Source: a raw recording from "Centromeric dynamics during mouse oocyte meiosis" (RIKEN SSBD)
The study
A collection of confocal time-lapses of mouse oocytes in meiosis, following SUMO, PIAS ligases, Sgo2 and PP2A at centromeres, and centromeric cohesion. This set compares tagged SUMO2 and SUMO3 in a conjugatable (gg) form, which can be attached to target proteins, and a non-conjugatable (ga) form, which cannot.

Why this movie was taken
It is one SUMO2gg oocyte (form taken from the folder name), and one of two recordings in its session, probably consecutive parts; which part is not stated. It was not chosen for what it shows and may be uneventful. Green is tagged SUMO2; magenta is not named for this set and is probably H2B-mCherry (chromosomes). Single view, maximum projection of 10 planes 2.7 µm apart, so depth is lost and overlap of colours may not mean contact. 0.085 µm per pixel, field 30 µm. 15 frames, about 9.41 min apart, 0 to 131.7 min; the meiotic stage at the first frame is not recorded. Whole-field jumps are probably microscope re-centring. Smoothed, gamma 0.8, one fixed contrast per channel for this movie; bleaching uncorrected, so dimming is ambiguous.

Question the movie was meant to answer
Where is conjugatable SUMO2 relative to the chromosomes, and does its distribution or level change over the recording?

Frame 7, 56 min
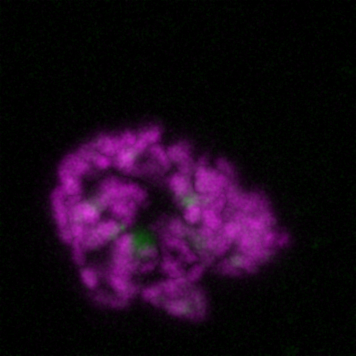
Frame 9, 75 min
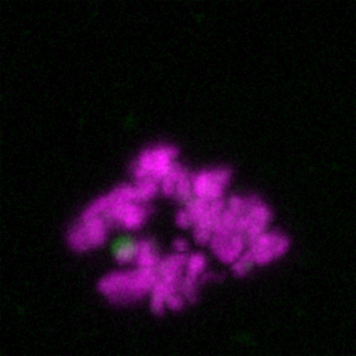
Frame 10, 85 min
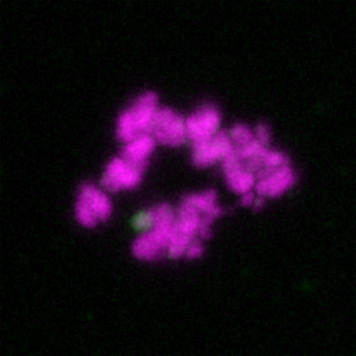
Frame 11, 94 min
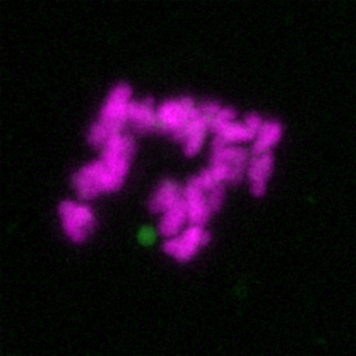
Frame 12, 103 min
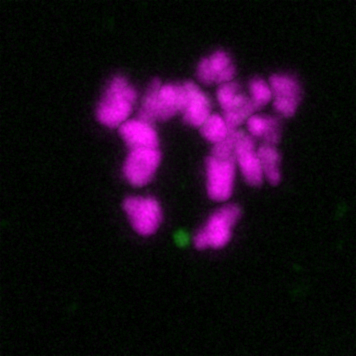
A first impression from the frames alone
A SUMO2-rich body exists in the open cytoplasm after envelope breakdown and shrinks at nearly constant peak. Seen: a round SUMO2 body is clear of chromatin at 94-113 min, narrowing from about 2 µm at 56 min to under 1 µm by 132 min. Its peak stays strong except for a dip at 113 min, while the chromosome haze falls to about a third of its 85 min level. Inference: a shrinking body with steady peak resembles a condensate dissolving at fixed internal concentration, more than bleaching of a fixed structure. It may be a nuclear-body remnant or new assembly. A SUMO3gg oocyte from the session reportedly also has a persistent body, so this may not be a single-cell accident. Small size and plane spacing limit peak measurements.

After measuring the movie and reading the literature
Round SUMO2 body outlives the oocyte nucleus
After the nucleus of one mouse egg cell breaks down, a round ball about 2 µm wide, rich in the tagged protein SUMO2, remains among or beside the chromosomes and shrinks for over an hour without dimming much; similar balls were seen in two of four other cells making attachable SUMO.

Untested first: no z-stack, mobility test, endogenous staining, marker, or ga oocyte filmed through breakdown was available. What the body is, where it comes from and whether it needs conjugation are inferences.

The nucleus of this oocyte breaks down between 38 and 47 min: tagged SUMO2 fills the germinal vesicle until then and afterwards remains on chromosomes and in a few compact spots. From 56 min one round body is present in 9 of 9 frames. Its diameter falls from about 2 µm to 0.8 µm at 132 min. In 3 of 9 frames it lies in a chromosome-free gap. Over 85-132 min the chromosomal SUMO haze falls to a third. The body's peak rises from 52 to 79 by 94 min, then stays between 64 and 77 except for 43 at frame 13. The observation is confirmed with that correction.

Round bodies occur in 3 of 5 conjugatable oocytes opened, this one included. In SUMO3gg L16 one is tracked for six frames; it shrinks unevenly, its peak falls by about a quarter, and it always overlaps chromatin. In SUMO2gg L19 chromatin-free bodies measure 1.05-1.21 and later 0.58-0.83 µm at a similar peak, but identity across the gap is not known. L25 and L21 have no clear body. The single ga oocyte has none, but only 1 of 3 comparable gg recordings has one, so this is no test of conjugation.

Inference: the body is most likely a nuclear-body-like condensate, left from the germinal vesicle or formed at breakdown. A dot near the nucleolus enlarges before breakdown, but cannot be linked to it. A nucleolus-like-body remnant and an over-expression aggregate remain open.

Fixed-concentration dissolution is not established. In a model of 2.7 µm planes, such a sphere should lose projected peak about in proportion to diameter; here the peak barely depends on it. Loss with concentration fits this oocyte better, but fixed concentration survives if sections are thin, and SUMO3 lies closer to it.

Could projection produce it? Projection hides contact with chromatin, and sparse planes can cause single-frame dips such as frame 13; uncorrected bleaching and smoothing affect absolute values. None readily makes a round body narrow for an hour at a steady peak.

The source paper was not found and the record has no text or figures. The nearest paper opened, PMC9194678, reports dot-like nucleolar SUMO and SUMO around chromosomes at resumption; the live shrinking body is what is left as new.

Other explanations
Identity:
1. Over-expression aggregate of tagged SUMO (about 25%). For: injected tagged protein; absent in 2 of 5 gg oocytes. Against: shrinks while cytoplasmic background rises slightly (0.3 to 2.3). Not excluded.
2. Nucleolus-like-body remnant (about 20%). For: in L16 the green-filled nucleolar disc at frame 6 collapses to a cluster where the body is later seen, with frame 9 missing. Against: in the main movie it appears to the left of the nucleolar remnant.
3. Centromeric or other chromosome-bound SUMO (<5% for this body). Against: chromatin-free in frames 11-13 and in L19. Possible for the weaker spots of L25 and L21.

Cause of the narrowing:
4. Fixed-concentration dissolution, the reader's reading (about 30%). For: level peak after 75 min; SUMO3 slopes; allowed if sections are thin. Against: a check for thicker sections; the low peak variation (CV 0.18) is unlikely under fixed concentration at every resolution tried (P about 0.01).
5. Leaving the focal planes (about 5%). Defocus should dim and widen rather than narrow at a steady peak; it may explain frame 13.
6. Bleaching of a fixed structure (<3%): should dim without narrowing.

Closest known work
- NEAREST OPENED: PMC9194678 (Udagawa 2022), passages. Same: SUMO in mouse oocytes; dot-like SUMO with PML clients in the nucleolus and SUMO on pericentromeric heterochromatin of maturing oocytes; SUMO with PML around chromosomes during and after resumption. Differs: mostly fixed cells; PML bodies absent unless forced. LEFT AS NEW: a time course of a round SUMO body after envelope breakdown, shrinking with little loss of peak, not in the passages read.
- PMC4616058 (SENP3, 2015), opened, passages. Same: SUMO-2/3 pathway in mouse oocyte maturation. Differs: protease localisation and conjugates by blot; no SUMO body in the passages read.
- PMC6138424, PMC5222697, not opened, abstracts: SUMO-dependent ring complexes on C. elegans bivalents.
- PMC8138125, not opened, abstract: general review of SUMO and condensates.
- PMC8082495, not opened, abstract: fibrillarin-GFP dots in oocyte nucleoli, no SUMO.

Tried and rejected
- First body measurement used a background ring overlapping the large early body; replaced by a check.
- Linking the growing germinal-vesicle dot to the later body: not traceable at 9.4 min spacing, with several spots at 47 min.
- Steady peak as proof of fixed concentration: disfavoured for this oocyte, not excluded.
- Using frame-to-frame smoothness to tell thin from thick sections: rejected, since the CV is equally unlikely (P about 0.01) at all resolutions modelled.
- Blob filter picks other spots in frames 6-7; not used there.
- ga L2 as a control for conjugation: rejected, since comparable gg recordings have a body in only 1 of 3.

